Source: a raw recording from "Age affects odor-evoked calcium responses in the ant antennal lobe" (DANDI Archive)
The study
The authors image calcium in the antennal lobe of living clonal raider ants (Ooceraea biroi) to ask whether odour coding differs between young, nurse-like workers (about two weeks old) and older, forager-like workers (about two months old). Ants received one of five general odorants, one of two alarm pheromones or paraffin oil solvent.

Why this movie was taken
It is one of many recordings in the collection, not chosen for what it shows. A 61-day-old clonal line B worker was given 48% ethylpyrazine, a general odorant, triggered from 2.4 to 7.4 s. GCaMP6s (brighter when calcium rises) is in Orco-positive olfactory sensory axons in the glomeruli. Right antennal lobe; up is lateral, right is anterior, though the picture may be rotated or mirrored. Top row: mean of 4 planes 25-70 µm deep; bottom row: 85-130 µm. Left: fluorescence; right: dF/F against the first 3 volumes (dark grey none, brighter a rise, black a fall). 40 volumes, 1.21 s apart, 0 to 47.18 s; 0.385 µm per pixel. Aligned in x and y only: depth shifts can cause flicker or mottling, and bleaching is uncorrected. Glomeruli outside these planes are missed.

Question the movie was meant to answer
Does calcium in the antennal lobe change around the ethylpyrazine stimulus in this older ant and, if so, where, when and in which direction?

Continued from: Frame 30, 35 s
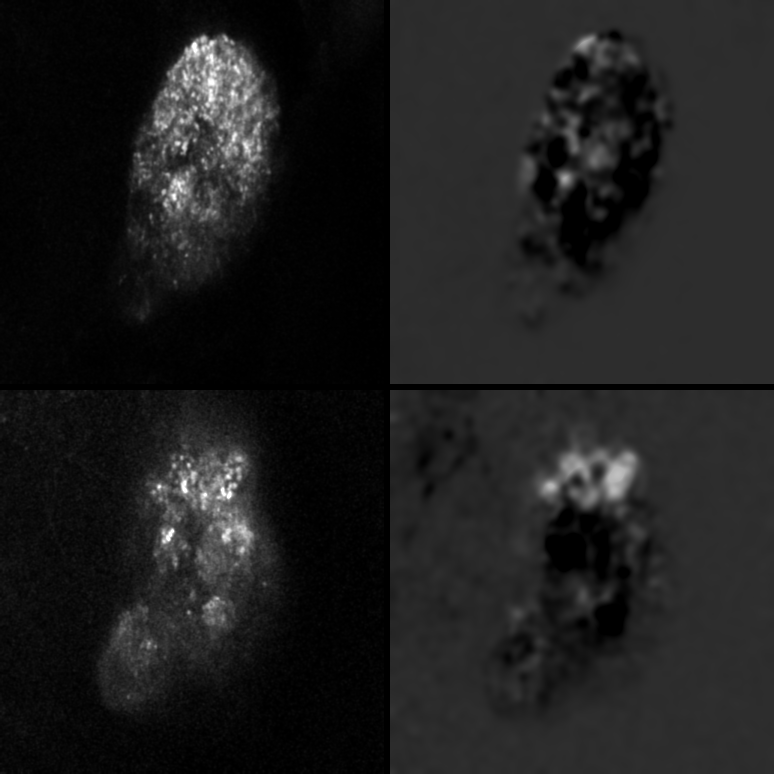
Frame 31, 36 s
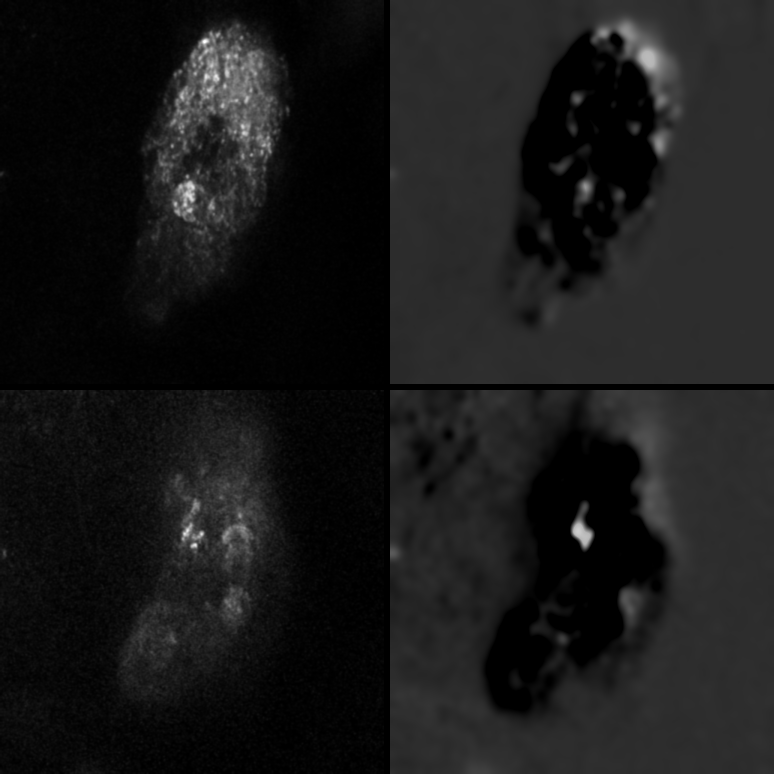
A third lurch has displaced the lobe, this one sideways as at 29 s and probably in depth too. The intense clump, small medial glomerulus and rounded medial region shift anteriorly together, and a fluorescent structure reappears at the posterior edge. Displaced tissue explains the apparent rises: the deep central spot is the clump, the crescent is the medial glomerulus and the superficial anterior-lateral rim is the shifted lobe margin. The deep lateral axons nearly vanish again, so the widespread darkening need not mean inhibition.

The three lurches fall about 3.6 s apart, interrupting the settling seen at 31 and 35 s. Repeated contraction of head or gut muscle is a plausible cause, but three events sampled every 1.2 s cannot establish a rhythm.

A rounded body beside the compact anterior terminals now shows a brighter rim around a dim centre, perhaps a glomerulus with peripheral sensory axons. About 29 s after odour offset, this volume cannot reveal an odour response.

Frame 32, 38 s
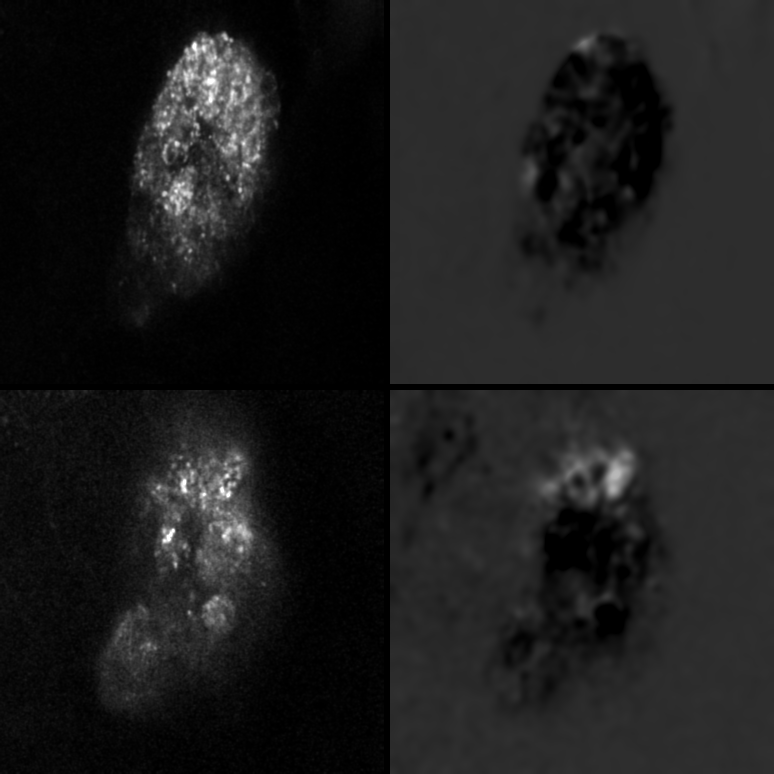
The brain has probably sprung back from its third lurch within one volume, returning to the partly recovered position seen at 34 s. The intense clump, small medial glomerulus and rounded medial region move back posteriorly together, and the stray structure at the posterior edge disappears. The deep lateral axons are bright and speckled again, their rise strongest anteriorly and again surrounding two dark centres. Lobe-wide darkening shrinks to the familiar falls just medial to that band and at the small medial glomerulus.

Superficial axons again show small ring-like profiles, as at 34 s. Their reappearance at the same stage of recovery suggests fixed glomerular structure entering the planes at a particular depth, rather than a changing calcium pattern. If slower settling follows, as at 31 and 35 s, the rings should fade and the lateral rise fill in.

The compact anterior terminals show only a faint patch. About 30 s after odour offset, no new input is evident.

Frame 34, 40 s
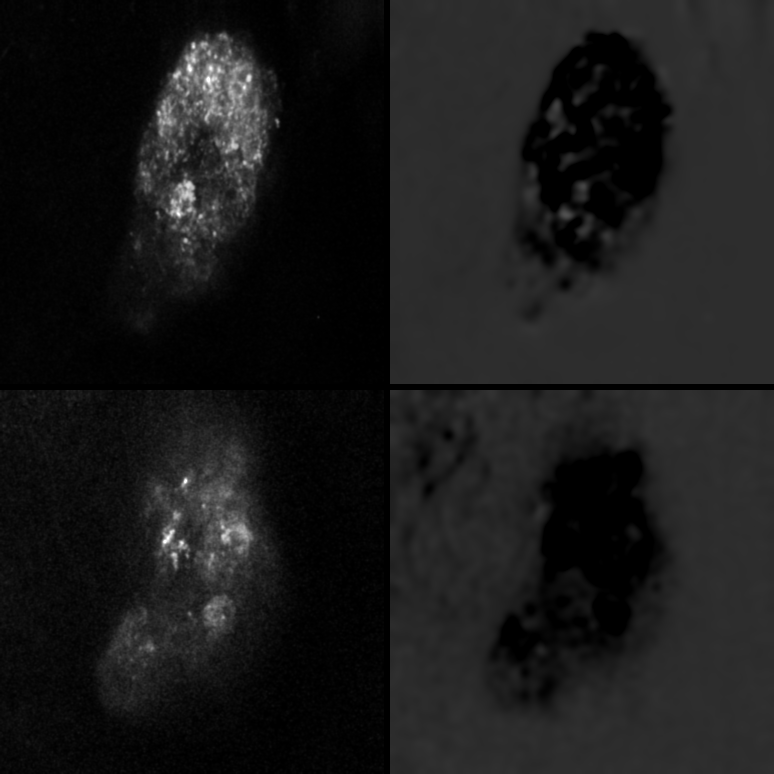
The brain settled further and then lurched a fourth time, probably again partly in depth. At 39 s the recovery matched the 38 s prediction: the superficial rings became less distinct, small central rises returned and the deep lateral rise filled in around its dark centres. That supports fast recoil followed by slower settling. By 40 s the speckled lateral axons have nearly vanished and almost the whole deep lobe is below baseline, while the intense clump becomes longer. The landmarks seem to hold still, but alignment has removed a lateral shift of nearly 3 µm in the superficial lobe, so sideways movement took part as well. This resembles 33 s, although superficial darkening is broader now and a compact clump of axons there stands out more clearly, so inhibition remains a poor explanation.

Four lurches, each three volumes apart, now make a repeating movement likely. Rhythmic gut or head muscle contraction is my guess, but sampling every 1.2 s could disguise a faster rhythm. Odour is not needed to explain it, because this ant's brain also lurches at irregular intervals in an ethanol trial. About 33 s after odour offset, no new odour-related input is evident.

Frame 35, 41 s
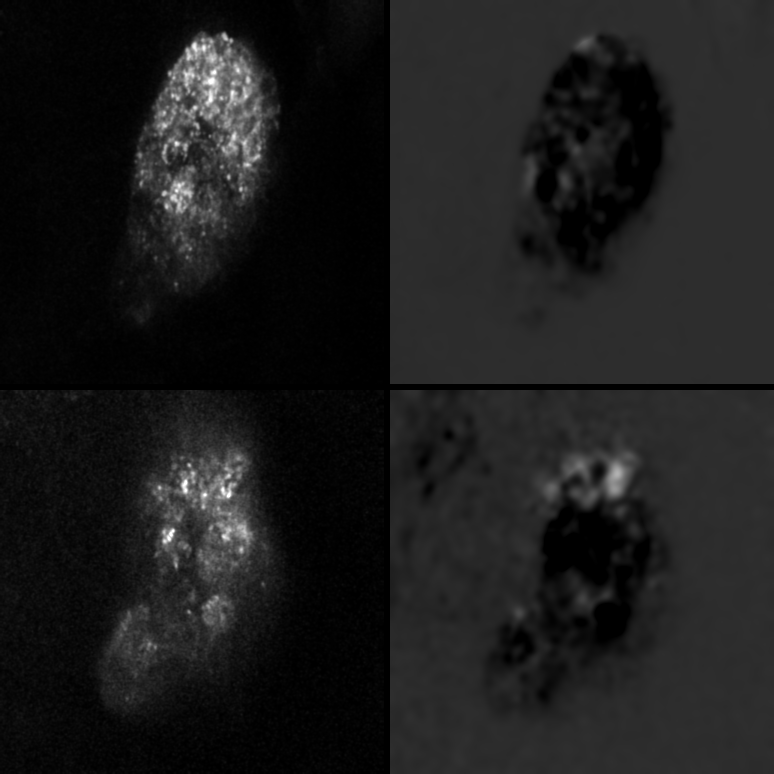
The brain has probably recoiled from its fourth lurch within one volume, returning to much the same partly recovered position as at 34 and 38 s. The deep lateral axons are bright and speckled again, and their rise, strongest anteriorly, surrounds the same two dark centres. The intense clump shortens as they return, while the falls just medial to that band and at the small medial glomerulus persist. In the superficial lobe, a ring-like profile reappears centrally, and the near-total darkening breaks into patches with a small rise at the lateral tip.

This third match strengthens the case for fixed glomerular structure passing through the planes, because fresh receptor-neuron firing would have to redraw both depths after each lurch. All four lurches may be one kind of movement sampled at different phases: the landmarks looked displaced at 29 and 36 s and nearly still at 33 and 40 s, but alignment had removed smaller sideways shifts from the latter pair.

The compact anterior terminals are now slightly below their starting level, though less so than the neuropil around them. About 34 s after odour offset, no new input is evident.

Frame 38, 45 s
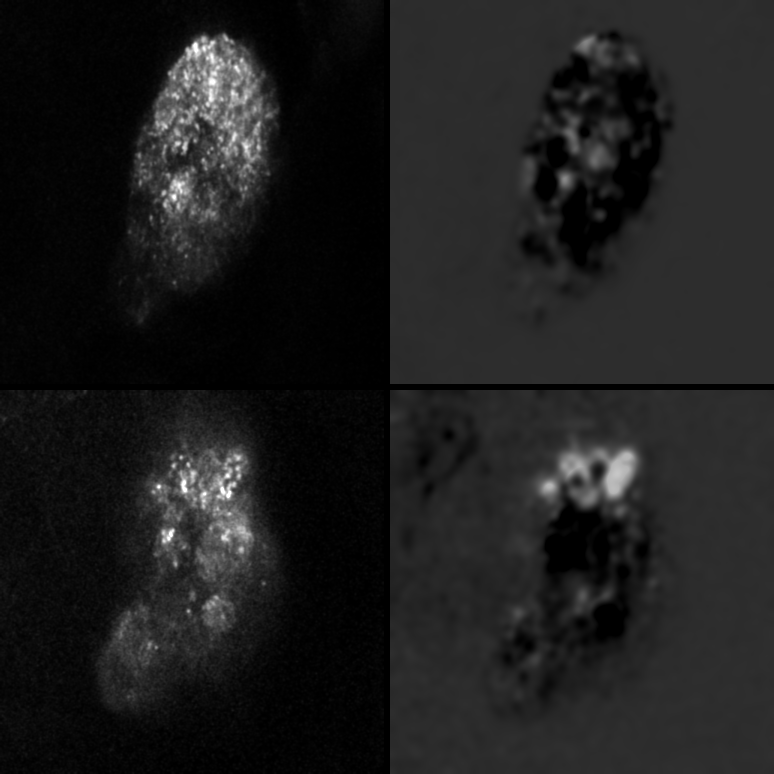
The lobe is probably settling without interruption after its fourth recoil, moving farther along the same depth offset. The deep lateral axons hardly change at 42 s, then brighten at 44 and again at 45 s; their rise becomes a filled anterior band and a sharp posterior spot, yet the same two dark centres persist. The intense clump stays dim, the superficial ring-like profile becomes less distinct and small rises grow centrally and at the lateral tip. This repeats the slow settling after earlier lurches. Gradual calcium entry could brighten the lateral axons alone, but it would not readily explain these matched changes at both depths.

A lurch three volumes after the last would have fallen at 44 s, but none appears. My 40 s inference of a regular repeating movement was therefore too strong: the contractions may have stopped, become irregular or been missed between volumes.

The compact anterior terminals lie close to their starting level while neighbouring neuropil is more than 10% below its own, so a residual calcium rise may still be masked by depth. About 38 s after odour offset, no new odour-related input is evident.

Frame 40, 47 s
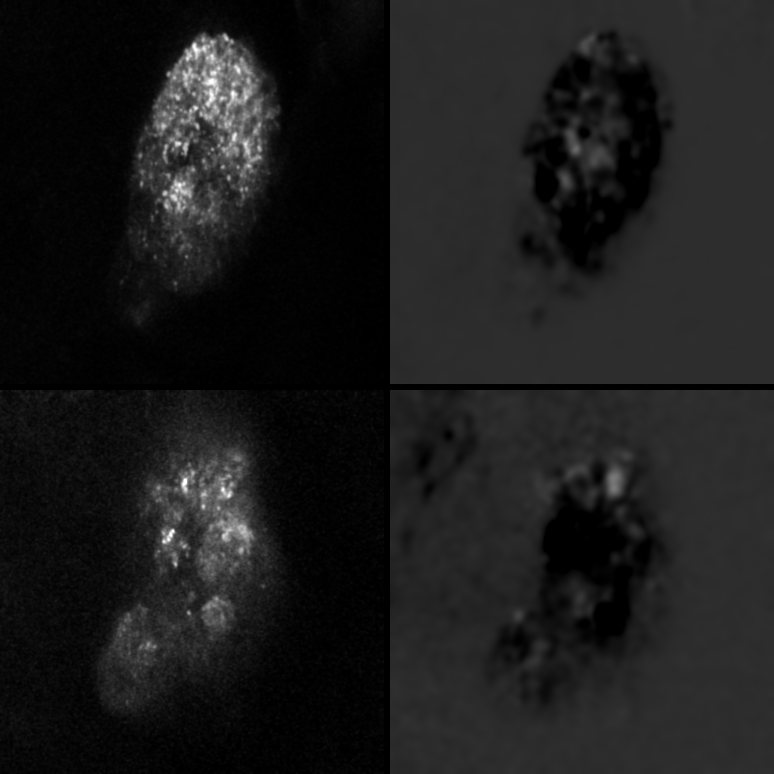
The brain has probably begun another displacement, at least partly in depth, smaller than the earlier lurches or caught partway. Settling levels off at 46 s, when the deep lateral axons look almost as they did at 45 s. At 47 s they lose most of their rise within one volume, but a patch near the anterior end and a faint ring around one dark centre survive. The falls just medial to them spread, the intense clump lengthens slightly and the superficial lobe darkens while its axons stay well textured. Fading calcium could dim the lateral axons, but the opposite change in the clump fits depth better.

The recording ends about 40 s after odour offset with one probable ethylpyrazine response. The compact anterior terminals rose from about 7 s, held roughly 15-25% above baseline from 11 to 27 s, and still stand out from neighbouring neuropil more than they did at rest. This ant's other ethylpyrazine trial recruits the matching site strongly and its ethanol trial does not, which supports odour-driven input. Movement here hides when the response ends, input to glomeruli outside these planes cannot be excluded, and one ant cannot show an age effect.

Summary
Olfactory receptor neurons carry odour information from the antenna into the antennal lobe, where axons sharing a receptor generally converge in one glomerulus. Spikes open calcium channels at their terminals, so GCaMP6s here reports the lobe's sensory input. The lobe was near rest at 0 s, and no clear rise emerged by 6 s. One compact anterior group of deep terminals then rose from about 7 s, near odour offset, reached about 17% above baseline at 11 s and 25% at 16 s, and was still at 24% at 23 s. It fell to about 8% by 28 s as the neuropil around it also dimmed.

Tissue movement probably produced most other changes. From 17 to 23 s the deep lateral axons alternately dimmed and brightened; from 23 to 28 s they stayed bright while deep neuropil just medial to them darkened, as if the lobe had shifted in depth. Abrupt displacements at 29, 33, 36 and 40 s each reversed within about one volume, followed by slower settling, uninterrupted from 41 to 46 s. Another, smaller displacement probably began at 47 s. Bleaching may contribute to the superficial darkening.

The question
Probably yes: calcium rose modestly in one compact anterior group of deep terminals, beginning about 5 s after the trigger and lasting well beyond the odour. The rise alone could be confused with depth drift, but this ant's other ethylpyrazine trial shows a much stronger rise at the matching site, and two other older ants show a compact rise in a similar place, all starting at 6 s. That timing suggests odour takes a few seconds to arrive. The same ant's ethanol trial shows no comparable rise there. When the response ended is unclear, because the terminals stayed brighter relative to their neighbours than at rest even when their own signal returned to baseline. The superficial lobe showed no sustained rise. Later lateral rises (23 and 38 s) and widespread falls (33 s) come too late and reverse with tissue position, so they are not good evidence for excitation or inhibition. Glomeruli outside these planes could have been missed. One older ant cannot test an age effect.

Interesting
1. The compact anterior terminals stayed well above baseline for about 20 s after odour offset, and the matching site stayed bright to the end of this ant's other ethylpyrazine trial. This could mean slow odour clearance, prolonged receptor-neuron firing or slow calcium removal; in Drosophila, calcium in receptor-neuron axons can also outlast an odour (PMC5960692). I am moderately confident that it is calcium, less so of the cause. A measured odour time course and antennal recordings would test it.

2. The response here was far smaller than in the ant's other ethylpyrazine trial, yet these terminals were nearly twice as bright at rest. Calcium left over from an earlier exposure could leave little room to rise, but a different imaging depth could do the same, and the order of trials is unknown. My confidence is low. Repeating the odour at increasing intervals in one fixed volume, with a calcium-insensitive marker, would test it.

3. Small ring-like profiles and dark centres reappear at the same positions after displacements (34, 38 s). Sensory axons may occupy glomerular rims and leave the cores to other neurites; in honeybees, one class of sensory axons is mainly restricted to the outer regions of glomeruli (PMC4148592). I am moderately confident that this is fixed structure, less so that each ring is a glomerulus. High-resolution stacks with synaptic and projection-neuron labels would test it.

4. The brain lurched four times about 3.6 s apart, recoiled quickly and then settled slowly. Head or gut muscle contraction in viscoelastic tissue could cause this. Similar, irregular lurches in the same ant's ethanol trial show that ethylpyrazine is not required. I am confident in the movement but not its source or rhythm, since no lurch appeared at 44 s. Faster imaging with simultaneous video or muscle recordings would test it.

